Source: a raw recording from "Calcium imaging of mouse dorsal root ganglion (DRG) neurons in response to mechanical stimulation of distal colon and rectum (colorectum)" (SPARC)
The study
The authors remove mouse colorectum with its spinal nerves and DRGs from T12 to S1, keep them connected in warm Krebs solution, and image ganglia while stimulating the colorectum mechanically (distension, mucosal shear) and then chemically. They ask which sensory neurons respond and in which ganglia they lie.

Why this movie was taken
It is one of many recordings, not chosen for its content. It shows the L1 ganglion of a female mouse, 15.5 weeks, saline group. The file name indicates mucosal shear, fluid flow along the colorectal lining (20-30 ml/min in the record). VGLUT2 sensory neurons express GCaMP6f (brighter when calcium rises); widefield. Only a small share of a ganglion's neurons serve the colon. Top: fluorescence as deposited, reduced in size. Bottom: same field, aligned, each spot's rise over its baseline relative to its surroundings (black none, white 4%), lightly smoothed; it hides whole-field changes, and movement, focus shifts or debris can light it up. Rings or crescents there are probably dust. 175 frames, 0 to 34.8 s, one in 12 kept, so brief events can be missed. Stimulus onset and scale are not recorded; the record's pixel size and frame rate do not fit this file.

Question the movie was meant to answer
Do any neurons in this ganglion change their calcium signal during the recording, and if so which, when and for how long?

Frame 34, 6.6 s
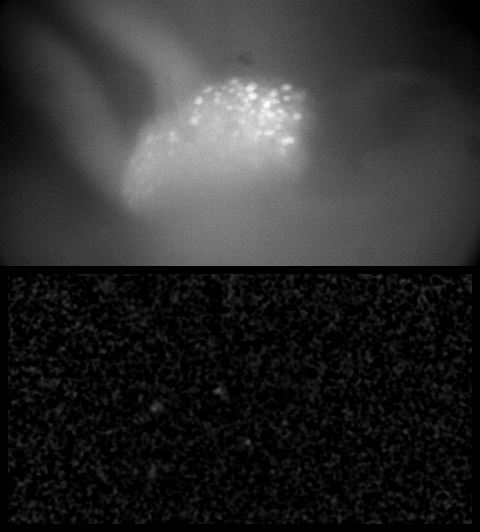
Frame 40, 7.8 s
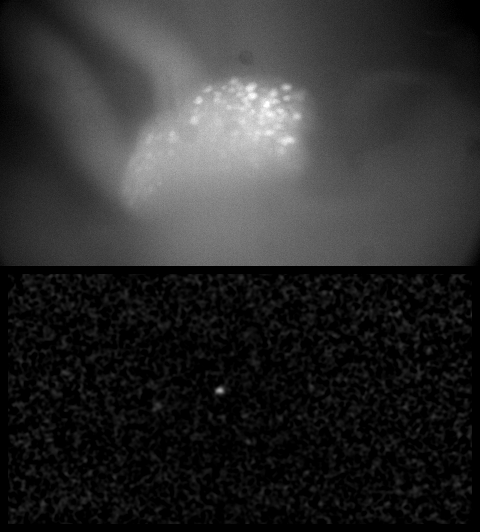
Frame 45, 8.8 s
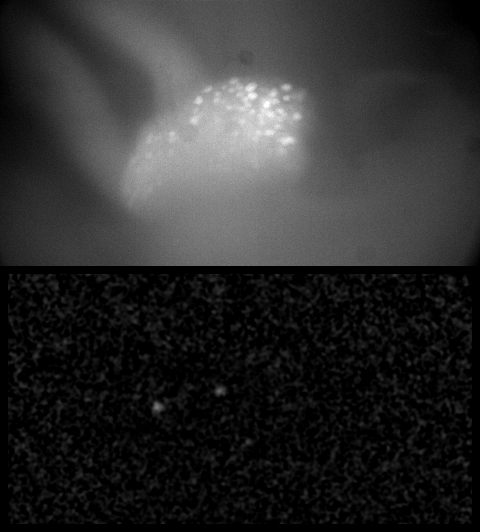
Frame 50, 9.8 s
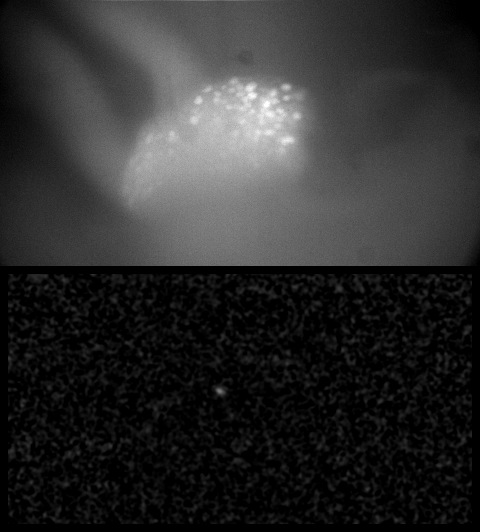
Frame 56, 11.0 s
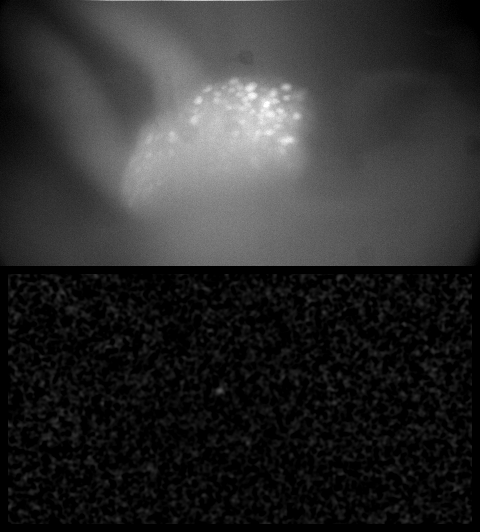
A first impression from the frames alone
Flank-row neuron starts just after the ganglion is tugged, fires in two humps, then goes silent while the ganglion stays displaced. Seen: no clear signal before about 6.0 s, a rise about 1.2-1.6 s after the ganglion shifts at 4.8 s, a near-loss at 7.8 s, a stronger second hump at 8.8 s and loss by 9.8 s, although the tissue stays displaced until 26.8 s. The earlier notes report that the same site fires at nearly the same time in another shear recording and during distension steps. Inference: it is the best candidate here for a colorectal afferent sensitive to both shear and distension that adapts within seconds. The two humps are unexplained; they could be two flow events, a tissue contraction or burst firing. The latency is long for a rapidly adapting ending, so slow build-up of flow or a secondary colonic movement is possible.

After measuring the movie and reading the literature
Colon-sensing nerve cell responds early, then fades
One nerve cell in a mouse L1 ganglion, 1 of 14 active spots there, brightened within about two seconds of the tissue moving in 4 of 4 recordings (2 of flow, 2 of stretching the colon), and it gave little or no response to the last, largest stretch step in 2 of 2 series.

The cause of this response cannot be tested here: flow, pressure and onset were not logged, and there is no no-flow control. What can be tested is whether the event is real and repeats.

It is real. A soma-sized spot in the flank of the L1 ganglion leaves a flat baseline at 6.2 s, peaks at 2.84% at 8.8 s and is back by 10 s, while the tissue stays displaced from 4.8 to about 26.7 s. Neighbouring somata and contrast are flat, and motion predicts at most 0.14%. The trace was measured in the fluorescence panel, not the processed one; it appears without alignment (r=0.905) and with separate flank registration. Reduction in size and keeping one frame in 12 cannot create it, but they do hide spikes and fine timing. The first reader's near-loss at 7.8 s is a dip to about half, followed by others, so irregular firing is the safer description.

It repeats. In 4 of 4 recordings of this ganglion (2 shear, 2 distension) the spot starts 0.4-1.6 s after the shift, with 0 of 221 frames active outside stimulation. Shuffled p is about 3e-5, or near 1e-3 allowing for 25 candidate sites. It is 1 of 14 active sites that does this; the other 13 do not. I infer a colorectal afferent excited in both stimulus types. Flow may act only through the wall stretch that accompanies it.

Decline within seconds is seen, but not in every run. Firing stops during displacement in both shear runs, then returns at 18.8 s in one, unrelated to displacement. In 2 of 2 distension series the cell answers steps 1-3 and little or not step 4: 1.00, 1.06, 0.84, 0.06%, and 2.30, 1.98, 1.27, -0.18%. This survives local registration and added alignment error, though the exact value shifts by up to 0.7%, and uncorrected traces dip at step 4 because of motion. The two distension series are probably, not certainly, separate trials.

The nearest paper opened, PMC7991386, already describes shear-and-distension cells, thoracolumbar ganglia included, but requires responses at all four pressures. A review calls such cells pelvic only, and splanchnic muscular afferents faster to adapt. What is left is one cell in one mouse that misses the highest step. Rising order makes fatigue the simplest reading. This is a new case of a known kind, not a new class; a random pressure order with logged flow would test it.

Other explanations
1. Motion, focus or light artefact, about 3% for the responses. Against: least signal at the largest displacement, flat neighbours, stable contrast. For step-4 silence about 10%: alignment choice moves that value by up to about 0.4-0.7%, and a soma leaving focus alone cannot be excluded by contrast of its neighbours.
2. Spontaneous bursts, about 5%. Against: 0/221 frames active outside stimulation; joint p about 3e-5. For: re-firing in lyr2_3 is unrelated to displacement (r=0.06, p=0.33). Off-stimulus windows are only about 4-8 s each.
3. Tug on nerve or ganglion rather than colon endings, about 8%. For: lag follows the shift. Against: silent while displacement is largest. A rapidly adapting tug-sensitive axon is not excluded.
4. Slow wall stretch or secondary contraction during flow, about 35%, overlapping with the best view. For: displacement climbs from 6 to 10 s in both shear runs; lag is longer in shear (1.6, 1.6 s) than distension (1.2, 0.4-0.6 s). Against: later events do not follow displacement.
5. Two flow pulses as cause of two humps: not supported. Irregular firing suffices, as transients last about 1.3 s. One frame in 12 was kept, so spikes cannot be read.
6. Two somata stacked in depth, about 10%: peaks agree within 1 px in 4 of 4 maps, but widefield cannot separate depth.

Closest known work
Nearest: PMC7991386 (opened). Same preparation, stimuli and shear-plus-distension class, including thoracolumbar ganglia. Left as new: one L1 cell that misses the fourth step in 2 of 2 series and so fails the four-pressure rule.
PMC6513768 (opened): same method, L5-S1; 18.4% of L6 cells muscular-mucosal; transients sum above 0.5 Hz. No L1.
PMC6288476 (opened at keyword passages, review): muscular/mucosal afferents pelvic only in mouse; splanchnic muscular afferents adapt faster than pelvic ones. Same: fast decline. Differs: shear-plus-stretch in L1, which PMC7991386 already reports.
PMC6971316 (opened at keyword passages): whole splanchnic nerve; phasic 80 mmHg distension scored as peak then sustained firing, ramp distension gives steadily rising activity. Differs: nerve-level sum, opposite to this one cell's loss at the largest step.
PMC3791392 (opened at keyword passages): stretch-evoked calcium in mouse rectal afferent endings; no shear, no L1.

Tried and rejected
Results against my reading: 13 of 14 active sites do not repeat across all four recordings. (220,124), co-active here, does not repeat in lyr2_3 and is partly active before the shift in lyr1_2. Later events do not follow displacement (main r=0.03; lyr2_3 r=0.06, p=0.33) or velocity (0.09, -0.07). Regressing on displacement leaves only 0.32 of 0.96% in lyr1_2 and 0.94 of 2.13% in lyr2_2; stimulus and displacement are collinear there, and step 4 argues the other way. Local flank registration lowers lyr1_2 responses to 0.80, 0.79, 0.47% and finds smaller shifts than the global one. Onset lag ranges 0.4-1.6 s, and changes at high thresholds.
Rejected: defocus of the field as cause of step-4 silence; one trial seen by two cameras for the shear runs. No L5 test of step-4 drop-out was possible: 0 of 12 spots step-locked.

